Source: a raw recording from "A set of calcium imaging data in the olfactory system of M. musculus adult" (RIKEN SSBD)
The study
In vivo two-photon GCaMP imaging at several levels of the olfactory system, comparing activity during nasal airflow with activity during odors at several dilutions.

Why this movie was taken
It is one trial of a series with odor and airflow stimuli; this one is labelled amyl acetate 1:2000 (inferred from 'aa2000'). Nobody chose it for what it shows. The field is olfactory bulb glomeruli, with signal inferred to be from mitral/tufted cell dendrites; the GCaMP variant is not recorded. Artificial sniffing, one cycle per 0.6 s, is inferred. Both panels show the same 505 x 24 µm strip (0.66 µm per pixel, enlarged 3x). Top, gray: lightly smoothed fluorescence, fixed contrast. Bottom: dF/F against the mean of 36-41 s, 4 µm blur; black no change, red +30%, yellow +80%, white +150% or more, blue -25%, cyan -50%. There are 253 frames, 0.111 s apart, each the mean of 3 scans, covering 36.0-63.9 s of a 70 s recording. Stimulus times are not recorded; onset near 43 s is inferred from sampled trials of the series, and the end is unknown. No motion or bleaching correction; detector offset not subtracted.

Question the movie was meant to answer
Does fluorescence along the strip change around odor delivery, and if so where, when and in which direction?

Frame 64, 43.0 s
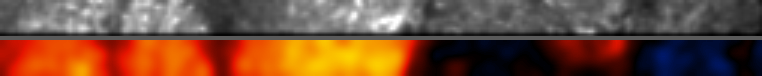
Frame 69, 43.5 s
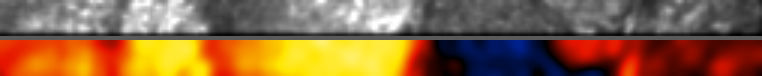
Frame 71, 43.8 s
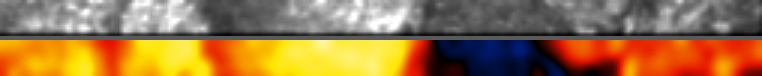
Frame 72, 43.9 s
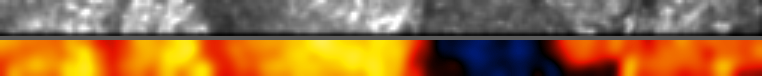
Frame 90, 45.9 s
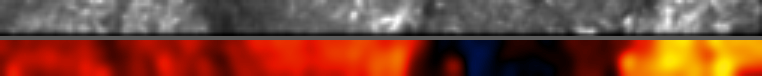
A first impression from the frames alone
A cell-sized element is excited inside a glomerular stretch that is suppressed. Seen: while the surrounding dendrites sit a few percent below baseline, one round spot stays positive, weakly at 43.0-43.8 s and clearly (about 15-20% by the display scale) in most sampled frames from 45.5 to 53.5 s. It is bright again at 58.3-59.0 s, above the rebound around it. It also departs from its surroundings before odor, for example at 40.0 s. Established: juxtaglomerular neurons with somata of roughly this size include inhibitory periglomerular and short-axon cells as well as excitatory external tufted cells. Inference: it could be one such cell or a crossing dendrite from an excited glomerulus. An inhibitory cell here could help suppress the stretch. The notes average over this spot, so they may understate the depth of suppression.

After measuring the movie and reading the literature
One independently active spot in a suppressed glomerular stretch
In one odor trial, one cell-sized spot stayed brighter than before while the tissue around it dimmed slightly, but it also pulsed before and after the odor and was quiet in the one airflow trial where the same tissue dimmed about as much, so it looks like a separately active element; what it is and whether the odor drives it are untested.

The tests that would settle identity and odor drive could not be run: there is one amyl acetate trial, no depth stack and no cell label. What follows is one site in one odor trial, compared with one airflow trial.

The spot is real. In 17 of 17 sniff-length bins from 45 to 55 s it is above baseline while its neighbors are below; in the airflow trial it is above in 0 of 17, with neighbors below in all 17. At 45.4-50 s it is +10.5% against -6.2%, and more in the less processed gray panel. It measures about 11 x 7 µm, cut by the strip edge, which fits a small soma but also a thick process or dendritic tuft.

It is not a steady odor response. It swells and fades over seconds, with four peaks: one before odor, two during it, one after. The place and shape are the same each time: the pre-odor and odor event maps correlate at 0.93, against at most 0.35 in 198 windows elsewhere. Before odor it is the most variable local site in the strip. The odor-period events are larger relative to surround, so odor modulation is plausible. Against that, half of the events fall outside odor, and the rise near 42.7-42.9 s may slightly precede the left glomerulus.

The display did not create it: gray and dF/F panels agree, and the peak lies above the dark bottom row. The blur enlarges it and lowers its amplitude, three-scan averaging cannot produce multi-second events, and lateral drift predicts about 1%. Axial movement is not excluded. The baseline choice sets the zero level, but the pulsing does not depend on it.

An inhibitory cell helping to suppress the stretch is not supported. In the airflow trial suppression is similar with the spot inactive, and the strong pre-odor event barely changes the stretch. Measurements leaning the other way are a spot rise ahead of the neighbors' fall and weak negative correlations (-0.45 before, -0.24 during odor); neither correlation beats chance, and the sign reverses after odor. A small contribution is not excluded.

The best account is a separately active element overlapping suppressed neuropil. The nearest paper opened, PMC3578271, already describes juxtaglomerular cells with varied odor responses; PMC10023654 describes spontaneous fluctuations in such cells. Only this single example is new. The source paper could not be found.

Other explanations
1. Inhibitory cell helping to suppress the stretch: not supported, about 7%. Against: suppression is similar in the airflow trial with the spot inactive (-3.9 vs -4.7%), so the spot is not needed there; the pre-odor event (core -10 to +16%) leaves the stretch at -0.5 vs -1.3%. For: spot and stretch are weakly anticorrelated before odor (-0.45) and during it (-0.24), the spot's rise precedes the neighbors' fall, and the pre-odor slope is -0.7% per +10% spot. Neither correlation beats phase-randomized traces (p 0.39 and 0.73), and the sign reverses after odor (+0.38). A small contribution in the odor trial is not excluded.
2. Glial calcium: about 10%. Multi-second kinetics fit and the promoter is unrecorded; onset timing is too noisy to exclude it.
3. Axial movement: about 5%. Surrounding structures kept their pattern (correlation 0.89-0.995), but depth cannot be tested.
4. Out-of-focus light from excited glomeruli: about 4%. Signal falls to about 0 between the left glomerulus and the spot, and left and right peak (43.7 and 45 s) when the spot is weak. Against this rejection: odor-period correlations of 0.42-0.52 with flanking glomeruli, though not above chance (p 0.28-0.39). After odor the spot is strongly anticorrelated with the left glomerulus (-0.92), which passive spill would not give; this is one event during an undershoot.
5. Lateral motion of a bright edge: under 2%.
6. Display, averaging or edge artefact: under 2%. See full report.

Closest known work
Nearest: PMC3578271 (opened, passages): in vivo imaging of juxtaglomerular neurons with ON, OFF and INHIBITED responses; ON cells cluster near ON glomeruli and show no clustering around INHIBITED glomeruli. Same: single-cell-sized signals differing from nearby glomeruli. Differs: dye-loaded cells, many trials, other indicator. What is left as new is only this example: one slowly active site within a suppressed stretch, seen with odor and not with airflow, once each.
PMC10023654 (opened, passages): 36 of 60 control adult-born juxtaglomerular cells show spontaneous calcium fluctuations in awake mice. Same: ongoing events without odor. Differs: identified cells, no suppressed surround.
PMC6597857 (opened, passages): artificial inhalation with GCaMP6f; interneuron somata are hard to see at rest but clear in response maps, and mitral/tufted suppression is described. Differs: identified cells, 0.25 Hz inhalation.
PMC4219419 (opened, passages): glomerular interneurons follow strongly activated glomeruli and tend to act together. Differs: our spot is alone in a suppressed stretch.
PMC6397951 (abstract only): glomerulus-specific onset latencies of juxtaglomerular cells.

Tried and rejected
Lateral registration and gradient-predicted change: too small to explain the spot. Spill from flanking glomeruli: wrong profile and time course. Sniff-locked component: amplitude and phase resemble the neighbors, so it reflects overlying neuropil. Spot-to-suppression coupling against phase-randomized traces: no relation above chance in any period. The AR surrogate test (0 of 5,000) is not relied on, because the baseline holds about one slow cycle. An earlier statement that the spot rises within 1-2 frames of the neighbors' fall was wrong and is corrected. The whole-strip scan found less variable compact sites before odor, near x=236 and x=223, so other active elements exist.

